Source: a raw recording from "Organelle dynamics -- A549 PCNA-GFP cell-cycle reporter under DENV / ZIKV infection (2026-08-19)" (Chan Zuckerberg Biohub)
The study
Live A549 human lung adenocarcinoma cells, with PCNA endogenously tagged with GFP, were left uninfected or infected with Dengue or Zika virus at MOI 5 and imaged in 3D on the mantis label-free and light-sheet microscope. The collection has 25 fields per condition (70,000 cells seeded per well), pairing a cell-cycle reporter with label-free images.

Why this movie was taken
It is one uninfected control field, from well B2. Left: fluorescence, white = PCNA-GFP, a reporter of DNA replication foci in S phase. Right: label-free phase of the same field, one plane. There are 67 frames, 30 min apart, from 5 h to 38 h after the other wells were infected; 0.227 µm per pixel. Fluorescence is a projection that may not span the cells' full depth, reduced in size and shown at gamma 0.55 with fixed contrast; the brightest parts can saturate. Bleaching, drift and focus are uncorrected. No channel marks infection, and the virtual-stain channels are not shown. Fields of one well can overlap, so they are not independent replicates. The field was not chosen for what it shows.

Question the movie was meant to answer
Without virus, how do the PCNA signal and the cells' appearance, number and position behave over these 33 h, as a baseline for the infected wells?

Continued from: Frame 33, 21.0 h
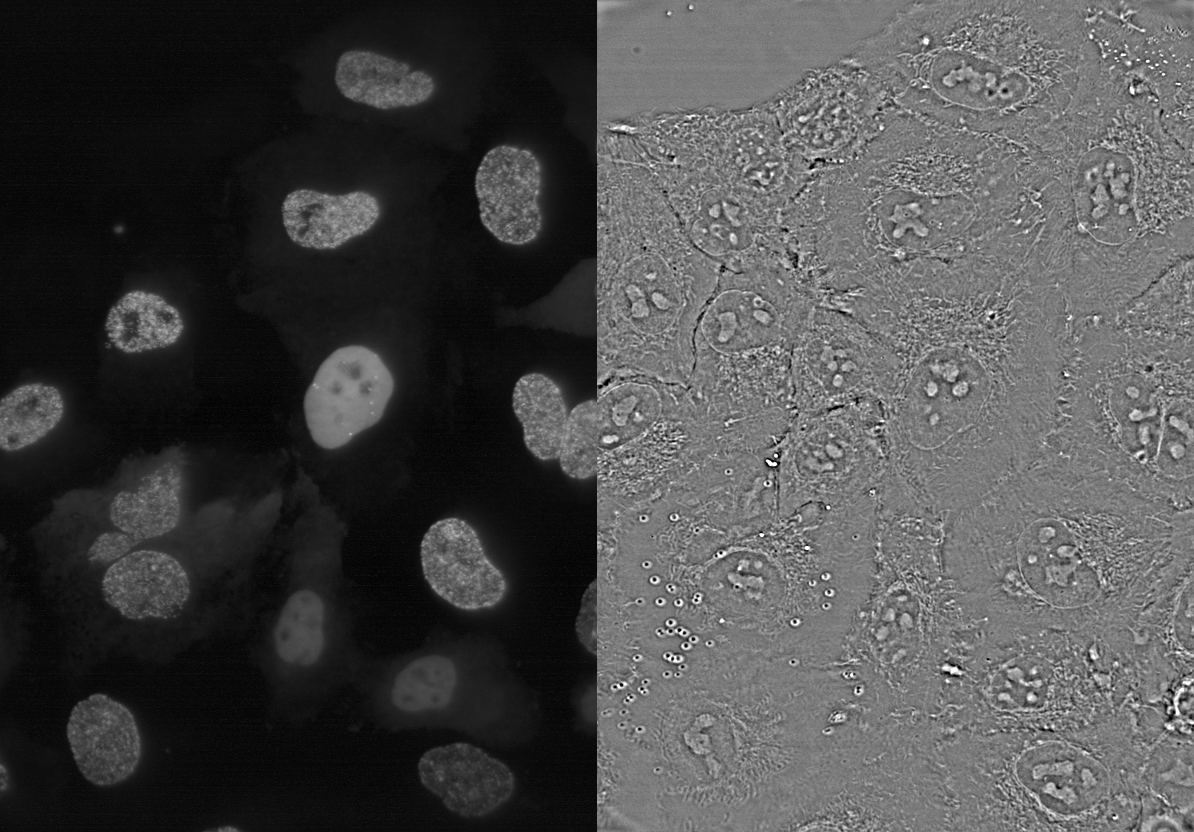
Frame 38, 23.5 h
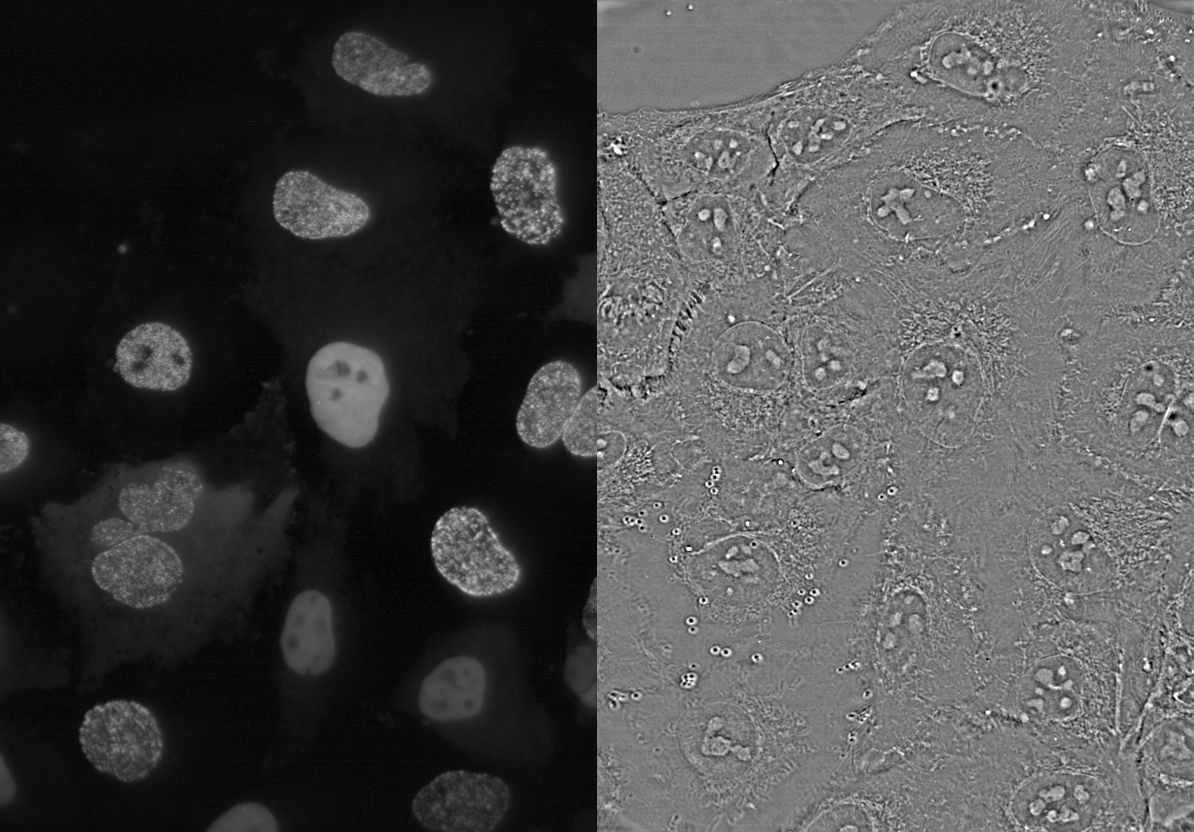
Several long-running replicators now move toward late S. In the upper right nucleus, fine puncta turn coarser from about 22.0 h and by 23.5 h form large bright clusters separated by darker nucleoplasm, the sequence the central cell showed before exit. If this is the cell that entered S at 6.5 h, it has replicated for about 17 h. The nucleus below and right of centre, in S since 9.0 h, coarsens more modestly. A nucleus at the bottom margin loses its foci between 23.0 and 23.5 h, probably another abrupt S exit.

The central cell stays smooth and loses most of its residual dots, so its G2 has lasted at least 2.5 h. The PCNA-positive newborns keep smooth, enlarging nuclei, as expected in G1, and the PCNA-poor edge daughters flatten.

At the left, a PCNA-dark cell thickens by 23.5 h behind a fringe of fine fibres and its nuclear outline becomes hard to see; it may be rounding for mitosis, but division is not shown.

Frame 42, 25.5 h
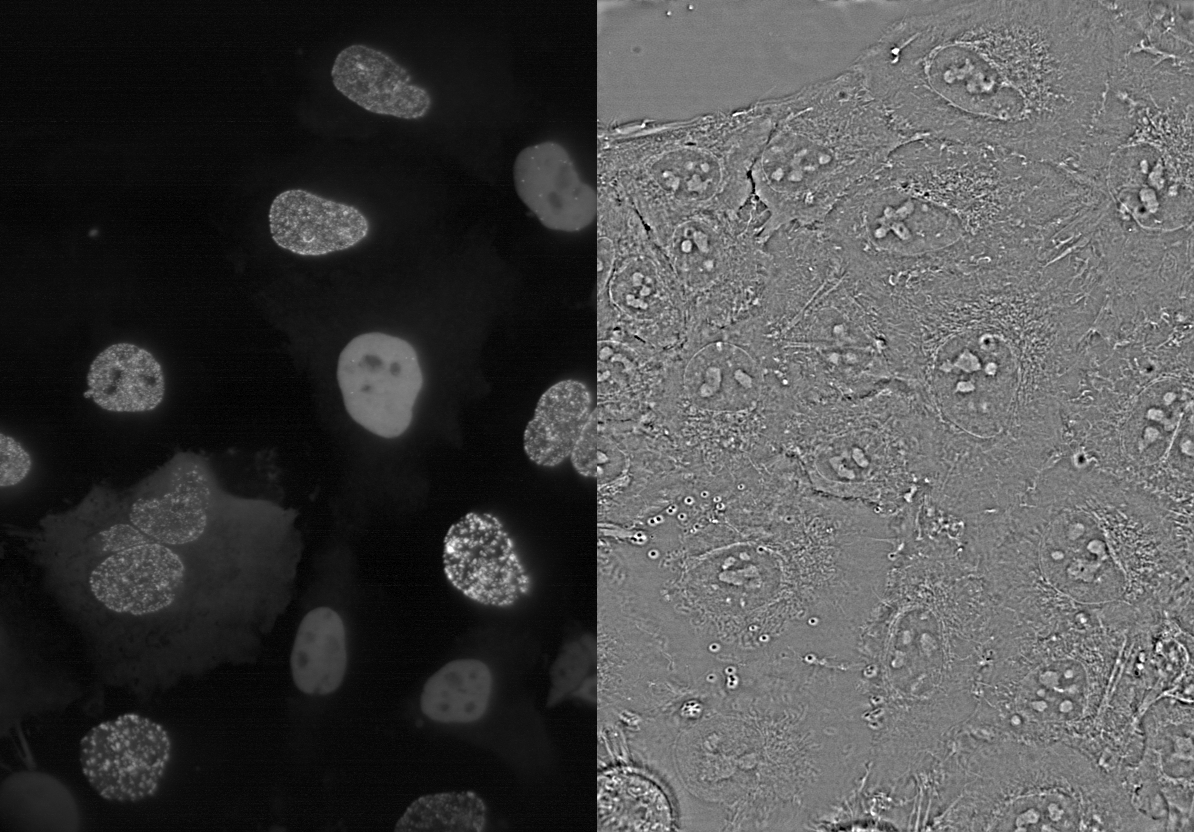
The upper right cell completes S phase, repeating the exit seen in the central cell. PCNA condenses into ever fewer, brighter clusters through 24.5 h; by 25.0 h isolated foci sit over a raised diffuse background, and by 25.5 h the nucleus is smooth with a few dots. Unloaded clamps have probably rejoined the soluble pool. This nucleus entered S at 6.5 h, so replication lasted about 18.5 h.

The nucleus below and right of centre, in S for about 16.5 h, now forms coarse clusters, and the lower-left nucleus coarsens too, so both are probably approaching late S. The central cell stays smooth without dividing, at least 4.5 h into G2, while the newborn pair shows no foci.

At the lower-left corner, a rounded cell with diffuse PCNA and retraction fibres appears by 25.5 h, probably in mitosis. The thick PCNA-dark cell at the left very probably divided: at 24.0 h it was rounded at the margin with faint PCNA spread through it and no nucleus, and by 25.5 h two smaller nuclei with several small nucleoli lie in its place. One of them could instead have moved in from outside the field.

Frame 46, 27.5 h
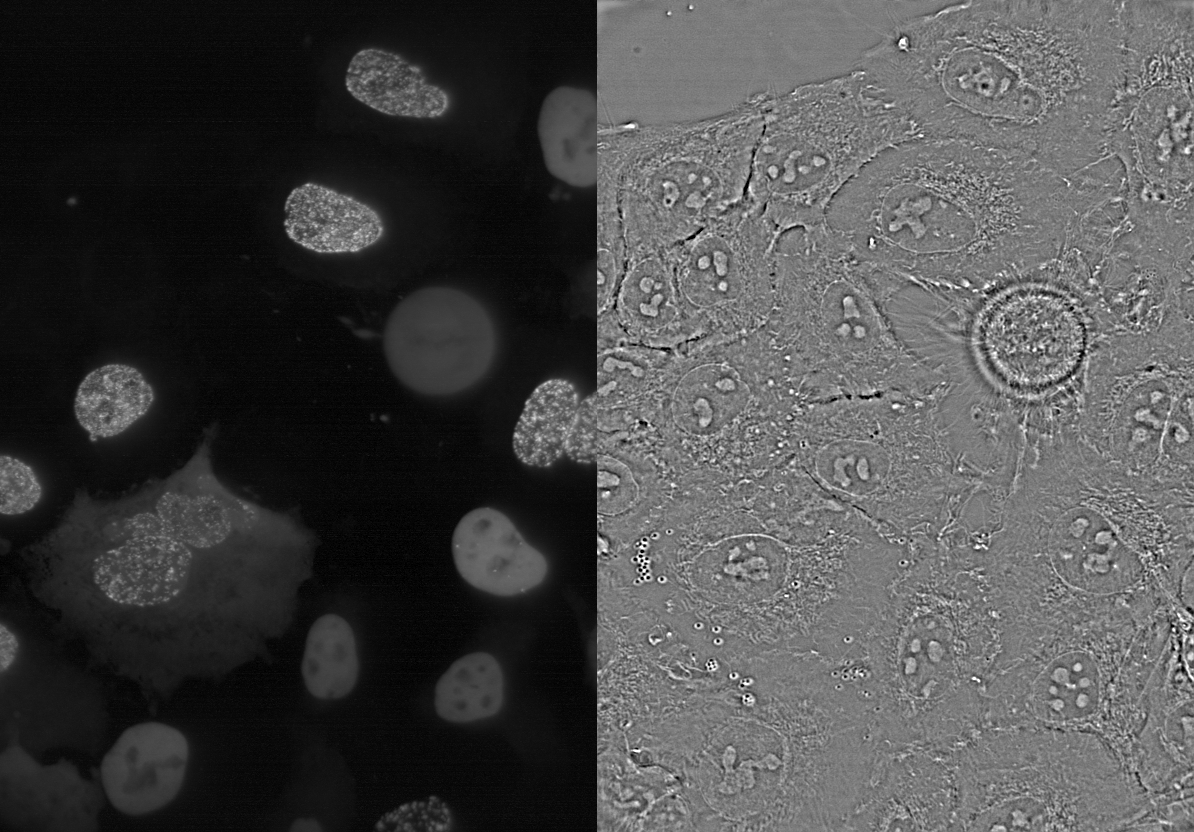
The central cell enters mitosis, so its smooth nucleus was indeed in G2. The nucleus is intact at 27.0 h. By 27.5 h the cell is a sphere on retraction fibres, with PCNA diluted through it after envelope breakdown. A thin dark bar across the middle is probably the aligned chromosomes, which exclude PCNA. Its G2 lasted about 6 to 6.5 h, longer than the 4 to 4.5 h of the cell that divided by 19.0 h.

Two more cells finish S. The lower-left nucleus keeps a few foci over raised diffuse PCNA at 26.5 h and is smooth by 27.0 h, after about 15 h of replication. The nucleus below and right of centre peaks in large bright clusters at 26.5 h, drops to scattered dots by 27.0 h and is nearly smooth by 27.5 h, after about 18 h. Clamp unloading is again far faster than the S phase it ends.

The paired nuclei coarsen together, probably nearing late S. The rounded corner cell becomes blebbed at 26.0 h and then flattens, supporting mitotic exit, though the field edge hides its full outcome.

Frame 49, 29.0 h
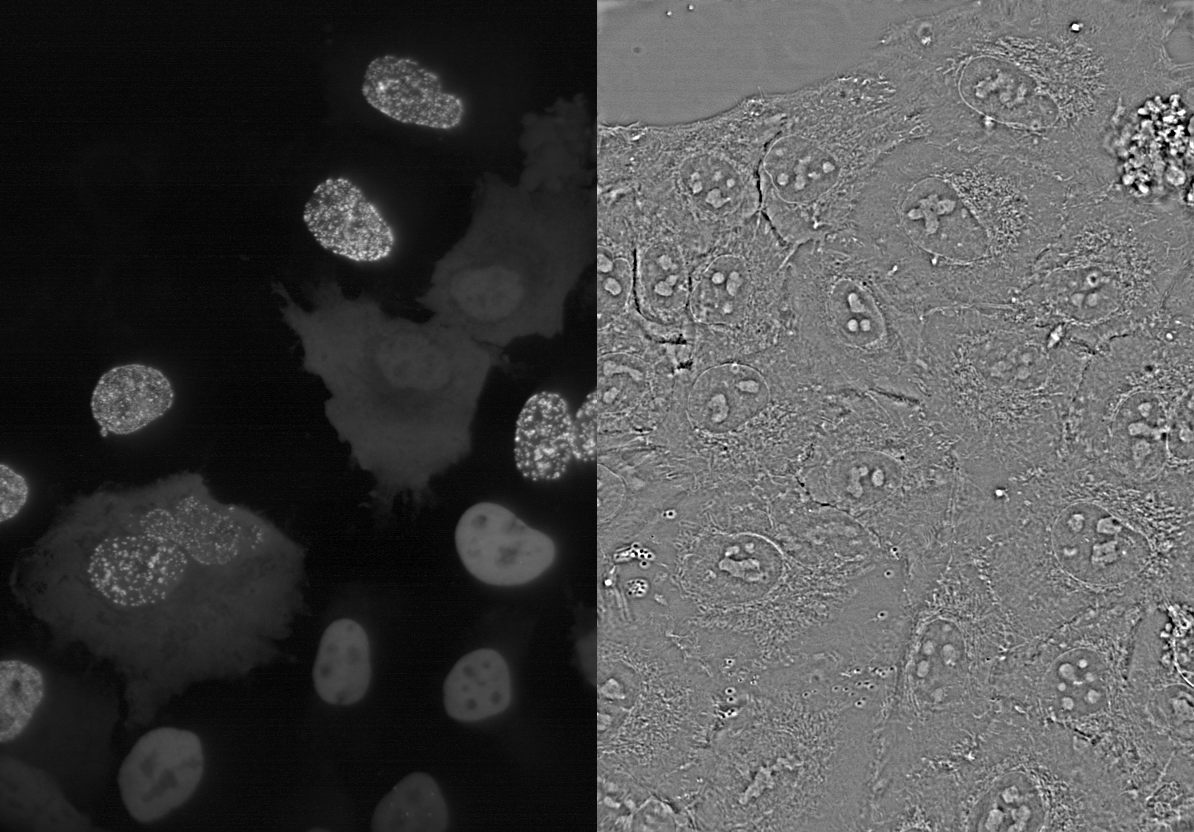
The central cell completes division, moving from aligned chromosomes at 27.5 h to two separate, blebbed daughters by 28.0 h. Both spread within another half hour. PCNA stays mostly cytoplasmic, but small nuclei are visible by 28.5 h and the upper one is clearly enriched by 29.0 h, so nuclear import resumes at slightly different rates in the sisters.

The upper right cell, probably the one that left S at 25.5 h, follows it into mitosis: its nucleus is intact at 28.0 h, and by 28.5 h the cell is round with PCNA diluted through it. That gives a G2 of only about 3 h. By 29.0 h it blebs vigorously, probably during mitotic exit as in earlier divisions; the field edge hides the daughters, so death is not excluded.

At the bottom margin, a nucleus goes from large clusters at 28.0 h to a few dots at 28.5 h, then smooth, another rapid S exit. The paired nuclei and lower-left cell develop coarser, more separated foci, consistent with later S.

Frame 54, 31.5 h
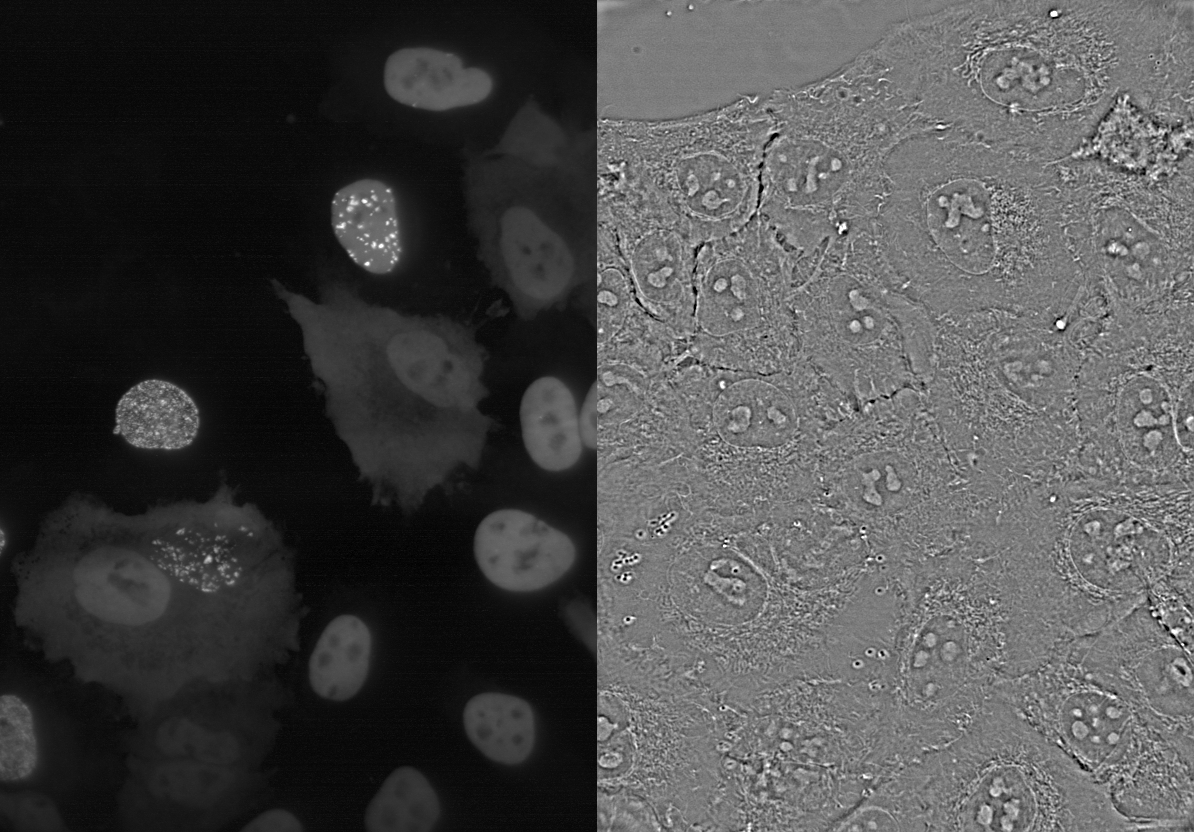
Several long S phases end almost together, as late-replicating DNA is completed and PCNA unloads. The binucleate cell's nuclei coarsen, then clear within about half an hour of each other: the outer one is smooth by 30.5 h, its partner nearly so by 31.0 h. Their S phase lasted roughly 20.5 to 21 h, and their near-synchrony supports shared cytoplasm. The uppermost nucleus goes from bright clusters at 31.0 h to smooth at 31.5 h, when its neighbour below keeps only scattered foci over raised diffuse PCNA.

In the lower-left cell, the larger nucleus is smooth by 31.0 h while its companion still replicates, so S exit is not tightly coupled there; two touching cells again become possible.

Below it, a smooth G2 nucleus breaks down. The cell rounds by 29.5 h, blebs at 30.0 h and by 31.5 h contains two small nuclei. If it left S at 27.0 h, G2 lasted about 2 to 2.5 h.

The central daughters keep importing PCNA. The upper right cell stops blebbing without fragmenting but remains thick, so its outcome is open.

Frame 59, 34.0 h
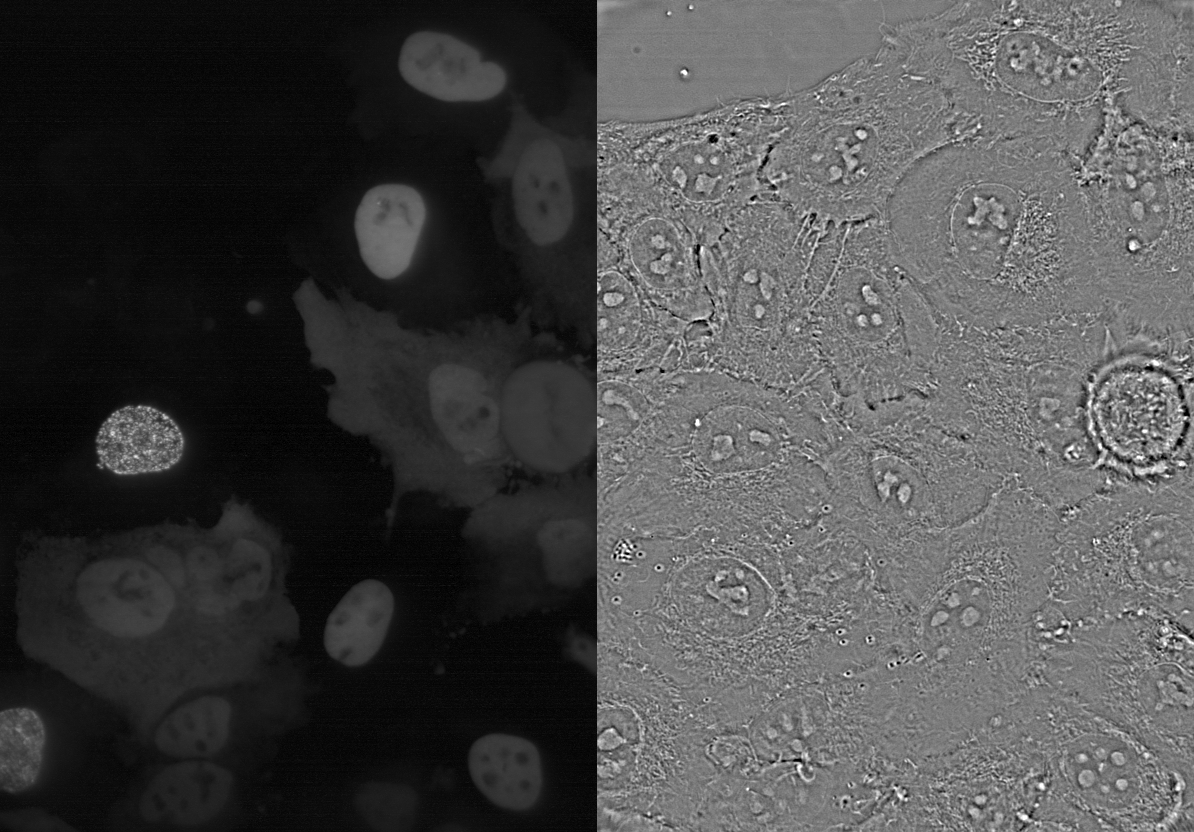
The wave of S exits now becomes a wave of mitoses. The binucleate cell's nuclei are still intact at 33.0 h; by 33.5 h a single large sphere with diluted PCNA replaces them, and by 34.0 h a faint dark band across it probably marks chromosomes. One rounded cell in place of two nuclei further supports shared cytoplasm, although the field edge could hide a second cell. Its G2 lasted about 2.5 to 3 h.

The cell below it, out of S since about 27.5 h, rounds at 32.5 h, blebs by 33.0 h and respreads with a re-forming nucleus by 34.0 h, after a G2 of about 5 h. The bottom-margin cell that left S at 28.5 h also rounds at 32.5 h, after a G2 of about 4 h, and then blebs and flattens. It is one of the rounded pair seen at 5.0 h and entered S at 10.0 h, so it has completed a whole cycle in about 27.5 h, roughly two thirds of it in S.

In the lower-left cell, the companion loses its foci by 33.0 h, about 2 h after the larger nucleus, and appears lobed among small nuclear bodies, so it is probably multilobed or micronucleated. The left-hand nucleus keeps replicating, while the lower newborn nuclei enlarge without foci, as in early G1.

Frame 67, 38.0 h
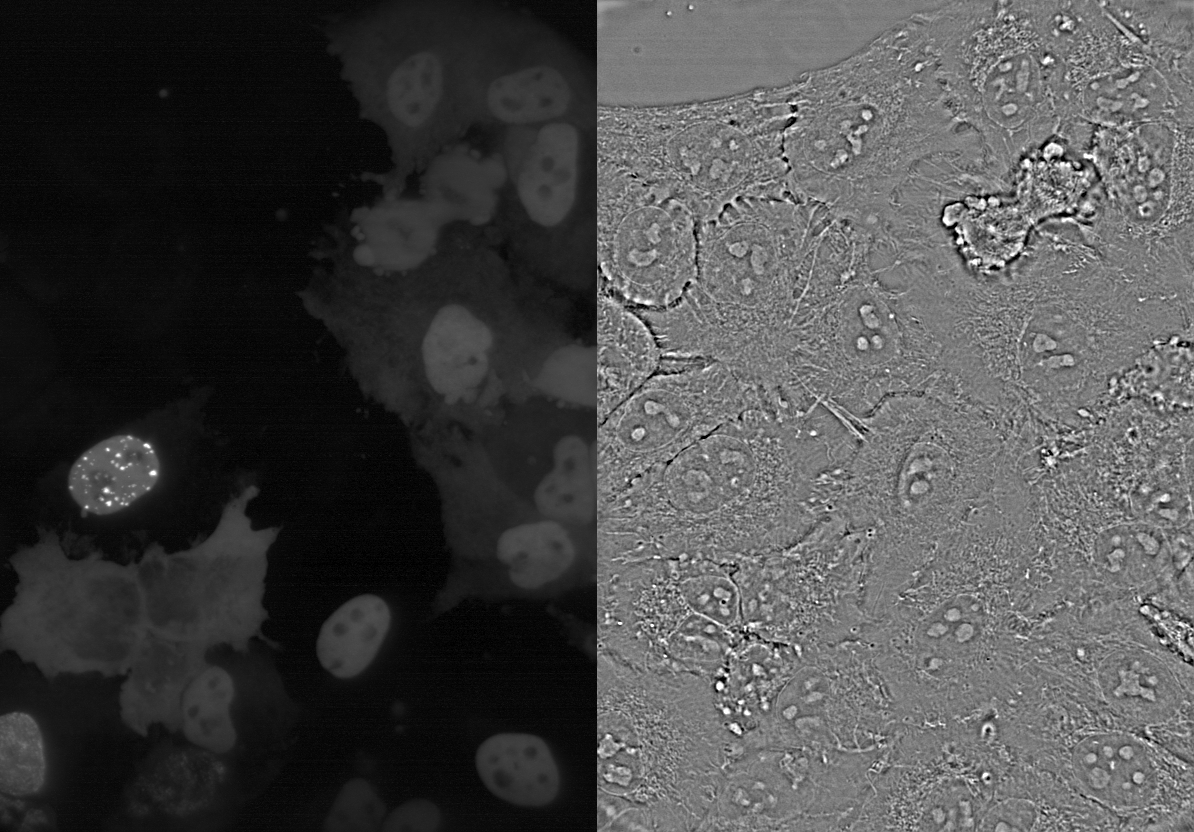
The mitotic wave continues, and one division looks multipolar. The lower-left cell still has separate nuclei at 35.0 h, with fading nucleoli, but by 35.5 h a single sphere with diluted PCNA replaces them, so they did share one cytoplasm. At 36.0 h the dark chromosome band forks like a Y, and by 36.5 h the cell blebs into three lobes, still separated by Y-shaped boundaries at 38.0 h. This is probably a tripolar division, as extra centrosomes in a binucleate cell could produce, though complete cytokinesis is unproven. PCNA stays lower in the new nuclei than around them, so re-import is slow.

The uppermost cell rounds by 36.0 h and is two by 36.5 h; its sister rounds by 37.5 h and splits by 38.0 h, after G2 phases of about 4.5 and 5.5 h. The binucleate cell at the right margin blebs from 35.0 h and re-forms nuclei by 36.5 h; a small body beside it fades by 38.0 h.

S entry also resumes: a daughter in the lower-left corner gains foci by 36.5 h, and the lower of the pair born near 30 h by 38.0 h, while its sister stays smooth. The left-hand nucleus condenses PCNA into large clusters, then shows scattered foci at 38.0 h, nearing S exit after about 19 h. No spread cell is seen dying.

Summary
PCNA-GFP reports the cell cycle through where the clamp sits: smooth in G1 and G2 nuclei, in foci on replicating DNA, and diluted through the cell once the nuclear envelope breaks down. At 5.0 h the cells were mixed in phase. Many fired origins between 6 and 19 h, each usually within one or two frames, and newborn cells began again at 36.5 and 38.0 h. Replication itself was slow: foci went from fine puncta to large clusters over about 14.5 to 21 h in the cells followed from start to finish, then cleared within about an hour as clamps unloaded. The central cell left S at 21.0 h, and most others followed by 33 h. G2 lasted about 2 to 6.5 h and ended in rounding, blebbing and respreading, with daughters importing PCNA into new nuclei. One cell was followed from newborn at 5.0 h to its own mitosis at 32.5 h, a cycle of about 27.5 h. Divisions were scattered up to 24 h, including three or four in cells almost without PCNA signal, and became frequent from 25.5 h. By 38.0 h most labelled nuclei were smooth, while one at the left was finishing S and another at the lower-left margin was still replicating.

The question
The movie answers this partly. Uninfected cells keep cycling: G1 to S entries (6.5, 10.0, 16.5, 19.0 h), S exits (14.0, 21.0, 25.5, 31.0 h) and mitoses (6.5, 9.5, 18.5, 27.5, 33.5, 35.5 h) are clear, with no definite death. Counted by eye in phase, about 18 nuclei or rounded cells become about 30, and open substrate along the free edge shrinks from roughly 18% of the field to about 5%. Tracked nuclei wander at about 2 to 4 µm per hour. Brief rounding and blebbing are normal here, so neither alone should be scored as virus damage. The limits are one field, lineages lost at its edges, and dividing cells almost without PCNA signal. PCNA brightness also dips across the whole field around 24.5 h and after 33.5 h, so focal texture is safer than brightness. Focal fraction changes with time, so infected wells need time-matched controls. Nothing here measures a viral effect.

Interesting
1. S phase looks long, at 14.5 to 21 h; with a PCNA reporter, three other human lines averaged 7.6 to 10.1 h [PMC6423720]. Nuclei in a second field of this well took about 15 h, so it is not a quirk of this field. Tagged PCNA, light exposure or replication stress could slow forks. The durations are fairly sure, the cause unknown. Test with EdU pulses in untagged, unimaged cells, DNA fibre assays and γH2AX.

2. G1 varies widely. The pair newborn at 5.0 h entered S after about 5 and 5.5 h, the edge daughters after about 7 and 8 h, the left daughter after about 12 h, and two cells born near 26 and 30 h after about 10.5 and 8 h. Yet both cells born by 19.0 h still showed no foci at 38.0 h. Because later-born cells did enter S, a general lengthening of G1 is not supported; a pause in some lineages is. Replication damage inherited from the mother can hold daughters in a p21-high G1 [PMC5364389], and lung cancer lines with normal p53 can enter such p21-dependent quiescence [PMC11876327]. I am sure of the delay in that pair, not of its cause. Test with lineage tracking, a CDK2 reporter, p21 and p53 staining, and varied light dose and density.

3. The multinucleate lower-left cell showed a forked chromosome band at 36.0 h and three lobes by 36.5 h, probably a tripolar division from extra centrosomes. Binucleate cells of other types usually do enter mitosis, and multipolar division is more frequent when p53 is abnormal [PMC3208627]. I am confident of one shared mitosis, less of three viable daughters. Test with centrin and tubulin labels, chromosome counts and longer tracking.

